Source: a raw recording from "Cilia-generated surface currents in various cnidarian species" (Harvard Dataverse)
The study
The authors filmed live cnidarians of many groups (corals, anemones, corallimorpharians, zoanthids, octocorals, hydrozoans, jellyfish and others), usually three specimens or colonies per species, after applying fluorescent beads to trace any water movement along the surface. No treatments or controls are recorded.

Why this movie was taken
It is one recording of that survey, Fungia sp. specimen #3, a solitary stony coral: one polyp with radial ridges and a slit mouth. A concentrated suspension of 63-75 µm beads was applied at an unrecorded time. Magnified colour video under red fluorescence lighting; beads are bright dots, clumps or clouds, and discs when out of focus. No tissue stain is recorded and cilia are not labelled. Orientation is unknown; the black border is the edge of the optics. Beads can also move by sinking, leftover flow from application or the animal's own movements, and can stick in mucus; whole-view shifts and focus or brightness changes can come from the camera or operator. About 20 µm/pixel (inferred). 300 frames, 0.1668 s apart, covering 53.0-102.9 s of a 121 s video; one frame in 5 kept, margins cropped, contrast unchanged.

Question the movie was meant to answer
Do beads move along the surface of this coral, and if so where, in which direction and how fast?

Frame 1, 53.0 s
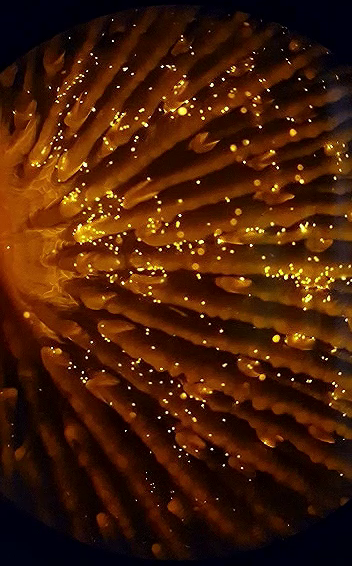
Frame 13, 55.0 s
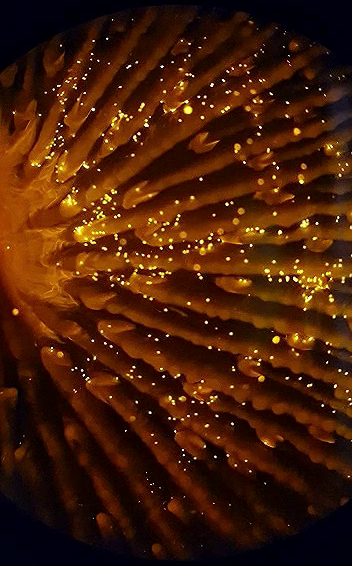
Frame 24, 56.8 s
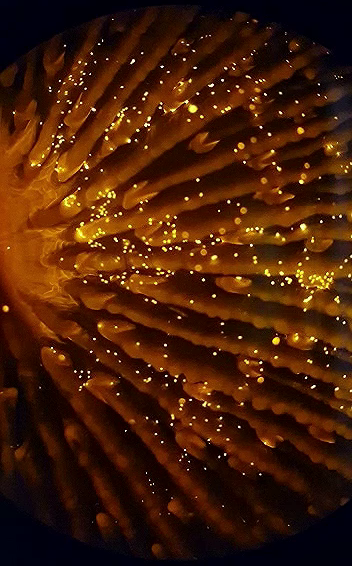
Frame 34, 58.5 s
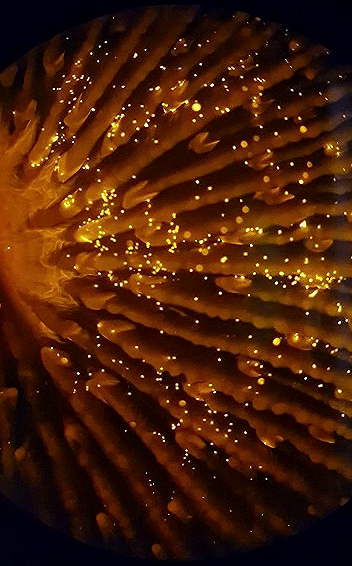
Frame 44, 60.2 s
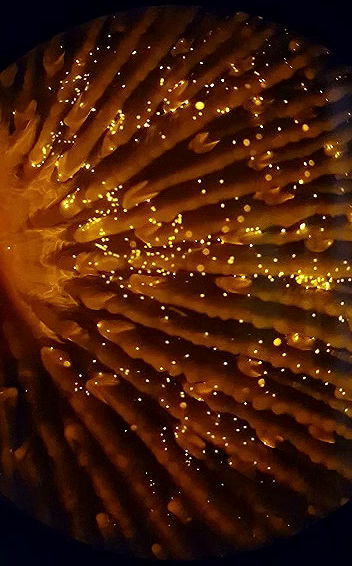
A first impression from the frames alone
Septal relief pairs outward valley streams with mouthward return over crests and tentacles, making fixed-sense loops. Tracked beads move outward over valleys but often mouthward beside tentacles and over crests. More than 200 tracks close loops, mostly 0.1-0.5 mm across in 3.5-9.5 s, with the same sense at a given site. A single bath current would not set opposed streams a fraction of a millimetre apart. Ciliary vortices are known in other corals, but a possible fixed map tied to septa and tentacles across a single large polyp deserves testing. It would make the skeleton and soft lobes part of the stirring device; whether the benefit is gas exchange, particle sampling or neither is a guess.

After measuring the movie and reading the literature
Mushroom coral surface holds fixed micro-eddies
In one filmed mushroom coral, beads circle in eddies a few hundred micrometres wide, and at all 11 spots visited by three or more beads every loop turned the same way, for tens of seconds at several spots, although most beads travel outward.

The motor is untested: there is no ciliary arrest, cilia image or side view. The anatomical rule also failed part of its test. What remains is a map of small, fixed eddies.

Fungia is one large polyp with radial ridges, grooves and scattered small tentacles. In specimen #3 most beads travel outward: 934 of 1,377 moving tracks end farther from the mouth and 147 nearer. The view does not move.

Some beads circle instead. At all 11 sites visited by three or more beads, every loop turns the same way (chance: median 3, maximum 7), and six of these sites span at least 25 s. Maps from beads seen only in the first half predict the motion of different beads in the second: 0.74 for radial velocity and 0.43 for turning, both lost when one map is shifted. At the clearest site an outward jet near 160 µm/s is flanked on both sides by mouthward flow near 110 µm/s in four of four quarters; a second site shows this in three of four. Such counter-rotating pairs are not shown to be general: 8 of 11 sites have an opposite neighbour within 600 µm, which is marginal (p=0.047), and 4 of 11 within 400 µm, which is not significant. Loop number proves nothing, because randomised tracks close nearly as often.

Flow is faster outward over grooves, but ridges are still outward on average. Mouthward motion is commoner on bright tissue beside tentacles than on bright tissue away from them, also at matched distance from the mouth (excess 0.15, CI 0.12-0.19; 26 of 35 tentacles). Yet the mouthward leg lies on brighter tissue at only 6 of 11 sites, and in specimen #1 mouthward patches are not brighter. Fixed turning recurs in specimen #1 and weakly in the crowded specimen #2, on few sites; neither shows pairs.

Cilia are the likely motor: water had settled, speeds are too low for wake eddies (estimate), and in Porites similar vortices vanish on ciliary arrest. Mouthward-beating patches and simple return water cannot be told apart from above, and a tilted loop would look the same.

The source paper (PMC13111671) already reports transport both ways at once and zones where particles turn. Black corals show counter-rotating ciliary vortices shaped by topography. The addition is the fixed spin and size of eddies within one polyp. Arrest and a side view are the next tests; benefit is a guess.

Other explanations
1. Bath or pipetting current with wakes behind tentacles (about 5%): one current could carry beads outward, but at about 0.1-0.3 mm/s and 0.5 mm the Reynolds number is about 0.05-0.15 (my estimate), too low for attached wake eddies; water had settled. No arrest control excludes it directly. Ambient drift added to the local map is likely in specimen #2.
2. Return flow by continuity (about 35%, a form of the best explanation): cilia beat outward everywhere and grooves and tentacles force recirculation. The top view cannot separate it from mouthward-beating patches, and the 6 of 11 site result removes much of the case against it.
3. Mislinked tracks (under 3% for the main sites): they can inflate loop numbers, not produce 11 of 11 pure sites or matching maps from different beads.
4. Projection (possible for shape, not for sense): a tilted or vertical loop seen from above still has a fixed apparent sense, so 'in-plane eddy' is unproven. Sinking or mucus strings alone (under 5%) do not give repeated same-sense circuits.
5. Tentacle waving (under 2%): the background is static.

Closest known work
Nearest is PMC13111671 (opened): same animals and probably the same recordings; both directions and turning zones are stated. Left as new: that the loops keep one sense at a site, their size, and the excess of mouthward motion beside tentacles in one specimen.
PMC7200650 (opened in passages): Porites lutea, vortices 200-500 µm, absent when cilia are arrested. Same scale and shows the cause; seen near the tissue under imposed flow, not mapped in plan on septa and tentacles.
PMC13319206 (opened in passages): black corals; 'ciliary flows interact with local coral topography to form ciliary vortices', including counter-rotating ones between polyps. Same idea; different order, no skeletal septa, between polyps instead of within one disc.
Shapiro et al. 2014 PNAS (PMC4169935): not available here, known only through citing papers.
Bouderlique et al. (ref. 10 of the source) and Lewis & Price 1976: cited by the source, not found or opened; they could hold more.

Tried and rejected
Loop count as evidence: rejected (randomised tracks 117-145 against 158). Mouthward leg on brighter tissue: significant by loop (115/158), gone by site (6 of 11). Valley-out/crest-back as a rule: rejected in #1. Counter-rotating pairs as a general feature: marginal in #3 (p=0.047 at 600 µm, 0.19 at 400 µm; nearest site opposite in 8 of 11, p=0.046) and 0 of 3 sites elsewhere. Loops clustering on tentacles: slight. Vertical looping from bead size: no difference. A check was a failed script. The source text was opened before the measurements were finished, but the main tests were those named in the finding.
Could processing make the result? Averaging cannot: the loops are single-bead tracks. Keeping one frame in 5 can mislink beads in crowds. Projection can hide the true plane of a loop. The excerpt is 50 s of 121 s, so permanence beyond that is unknown.

